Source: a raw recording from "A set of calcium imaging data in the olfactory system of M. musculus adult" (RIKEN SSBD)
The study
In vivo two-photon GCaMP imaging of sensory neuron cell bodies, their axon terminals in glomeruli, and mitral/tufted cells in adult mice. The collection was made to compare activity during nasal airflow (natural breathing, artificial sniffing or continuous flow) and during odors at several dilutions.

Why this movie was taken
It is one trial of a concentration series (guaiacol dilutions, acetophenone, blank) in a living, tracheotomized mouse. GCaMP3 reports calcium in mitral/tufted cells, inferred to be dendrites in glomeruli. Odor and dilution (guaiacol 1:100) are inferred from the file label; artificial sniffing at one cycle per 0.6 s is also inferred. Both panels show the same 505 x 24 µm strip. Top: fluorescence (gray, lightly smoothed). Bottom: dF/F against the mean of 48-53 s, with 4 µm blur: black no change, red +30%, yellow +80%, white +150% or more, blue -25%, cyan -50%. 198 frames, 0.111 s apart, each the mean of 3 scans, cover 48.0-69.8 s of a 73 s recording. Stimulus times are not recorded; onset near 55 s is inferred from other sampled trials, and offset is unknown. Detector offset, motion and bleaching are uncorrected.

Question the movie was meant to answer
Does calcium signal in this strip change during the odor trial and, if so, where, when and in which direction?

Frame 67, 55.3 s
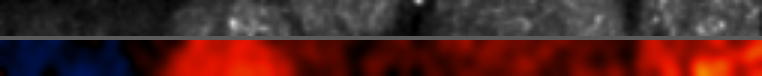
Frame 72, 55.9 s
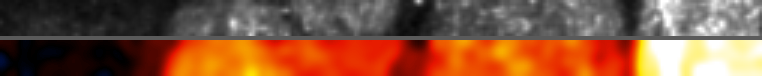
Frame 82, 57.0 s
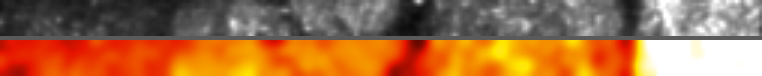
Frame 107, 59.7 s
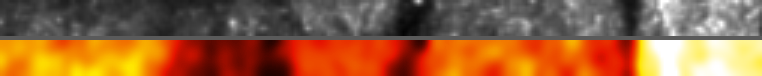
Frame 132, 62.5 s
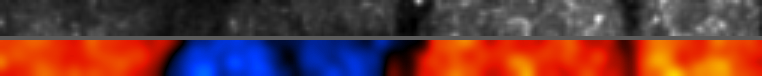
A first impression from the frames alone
An early-responding glomerulus switches from excitation to suppression during continued odor, while its neighbour stays excited. Seen: the farther patch is among the first excited at 55.3 s and is strongly driven at 57.0 s. It fades at 59.2-59.7 s, is near rest at 60.4 s and partly below rest at 61.1 s. The adjoining patch and all other groups are still strongly excited at that time. The adjoining patch collapses only between 61.1 and 61.6 s, yet both end suppressed, so they reach a similar state by different routes. Established: sensory adaptation, presynaptic GABA feedback and lateral inhibition can each reduce tuft responses. Inference: the sharp edge and the neighbour's steadiness favour a glomerulus-specific mechanism. According to the summary, this patch did not fade early at weaker dilutions, which would fit high-affinity receptors desensitising or their neurons entering depolarization block at high odor concentration.

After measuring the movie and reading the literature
Strong odor fades quickly in one glomerulus
In one trial at the strongest guaiacol concentration, one patch of mouse olfactory bulb output fibres responded early and then faded to its resting level within about six seconds, while the patch beside it kept responding; in single trials at two weaker concentrations the first patch did not fade.

First, what could not be tested: there is no repeat of guaiacol 1:100, sensory input was not imaged, no inhibition was blocked, and odor times are unrecorded. The fade is seen in one trial; its cause is inference.

Each glomerulus gathers input from sensory neurons carrying one receptor type (established), so two neighbouring patches of mitral/tufted dendrites can handle an odor differently. At guaiacol 1:100 the patch farther from the gap responds at 55.0 s, holds crests near +130% for three sniffs, then declines at each of eight successive sniffs to 0% at 61.0 s. The adjoining patch keeps crests of +90 to +107% until 61.1 s. All 24 tiles of the first patch lose over half their signal and none of 21 in the second do. In the single trials at 1:2700 and 1:8100, none of the first patch's 24 tiles fade.

Processing is unlikely to have made this. Each frame averages three scans (0.11 s), far shorter than the fade. Measurements used the lightly smoothed grey panel, not the blurred colour panel. The unknown detector offset alters the peak, not the return to +2%. In-plane shifts are under 0.3 um during the fade. Depth was not measured, but the two patches share the plane. The excerpt ends at 69.8 s, so full recovery is unseen.

The claimed switch to suppression while odor continues is not supported. The patch averages -5% just before the presumed odor-off, inside the blank's range, and 0 of 24 tiles pass the blank's limit, though the same test finds 23 of 24 with acetophenone. Haze might hide a fall to -20% at most. The clear drop, to about -36%, follows the neighbour's collapse and occurs in 3 of 3 guaiacol trials, so it looks like an after-odor undershoot.

Several results cut against a simple story. The neighbour fades at weak dilutions instead (9 of 21 and 21 of 21 tiles). The first patch's baseline was lower at 1:100, and its absolute early brightness is no greater than at weaker dilutions. Acetophenone suppresses it outright. A far-left group grows as it fades (r = -0.94), but that correlation is positive in the other three odor trials.

Adaptation of this glomerulus's input remains the best guess, at about 55%, with inhibition between glomeruli the main rival. Glomerulus-specific adaptation at high concentration is in print: glutamate imaging shows it and mitral/tufted calcium follows (PMC8059884). High affinity and depolarization block are untested. The source paper, probably Iwata et al. 2017, could not be read.

Verdict: a real fade in one trial, a new example of a known kind.

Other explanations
1. Inhibition between glomeruli (about 28%; untested). For: at 1:100 group A climbs from +5% at 55.6-56.2 s to about +235% at 60 s while P falls (slow-signal r = -0.94 over 56.5-61 s); acetophenone suppresses P. Against: two monotonic trends in 1 trial correlate trivially, and the same correlation is positive in the other three odor trials (+0.23, +0.67, +0.65). With acetophenone P falls at 54.9-55.2 s, before A rises at 55.6 s. N, on P's other side, is spared.

2. Depolarization block of sensory neurons, the first reader's suggestion (about 5%; untested). P keeps sniff modulation while fading (amplitude 0.021, as at baseline 0.021; 0.033 early). This shows remaining phasic signal but does not separate block in some neurons from adaptation.

3. Presynaptic GABA-B feedback (about 5%; untested). PMC8059884 argues it contributes little to temporal dynamics.

4. Focus loss, drift, bleaching or display processing (about 4%). During the fade the shift in P is at most 0.15 px and r = 0.96 with the baseline pattern. Depth was not measured directly, but N and P share the plane and only P fades.

5. Falling odor delivery (about 3%). N is flat while A and M rise.

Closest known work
Nearest: PMC8059884 (opened). Same: some glomeruli go from sustained transients at low concentration to strong adaptation at high concentration, while others facilitate or do not change. Its Fig. 5E caption says the most sensitive glomerulus adapts more at 1:10 while others facilitate, resembling P and A. Differs: glutamate sensor and red calcium, other odors, averaged trials. It also finds suppressive calcium responses very rare in glomeruli with excitatory glutamate signals. Left as new: the guaiacol example itself, and the reversed dependence in the adjoining glomerulus, each from single trials.

PMC4585128 (opened in part): habituation of M/T glomerular signals after 30 s odor reflects reduced peripheral input; it cites Lecoq et al. 2009 for fast peripheral adaptation at high concentration. Differs: uniform across glomeruli, moderate concentration. Lecoq (PMC6666444) could not be opened.

PMC5719977 (opened in part): mitral cell bodies adapt heterogeneously to continuous odor (71% adapt, 10% rise). Differs: somata, slower.

PMC11908152 (opened in part): M/T glomeruli whose responses rise then fall with concentration; the authors say this is not rapid adaptation, so it differs from P.

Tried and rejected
Repeated or saturated frames (rejected). Lateral drift (rejected); depth drift only indirectly argued against. Clipping to black (0% of P pixels after odor). Unknown detector offset: changing it moves P's early response between 96 and 120% but leaves the late value at 2%. A as a necessary cause of P's suppression (acetophenone shows the reverse order; correlation positive in the other odor trials). P below rest during odor (not beyond the blank). P as the uniquely most sensitive glomerulus (not supported). One registration script failed on a parameter and was rerun. All ten literature searches were used.

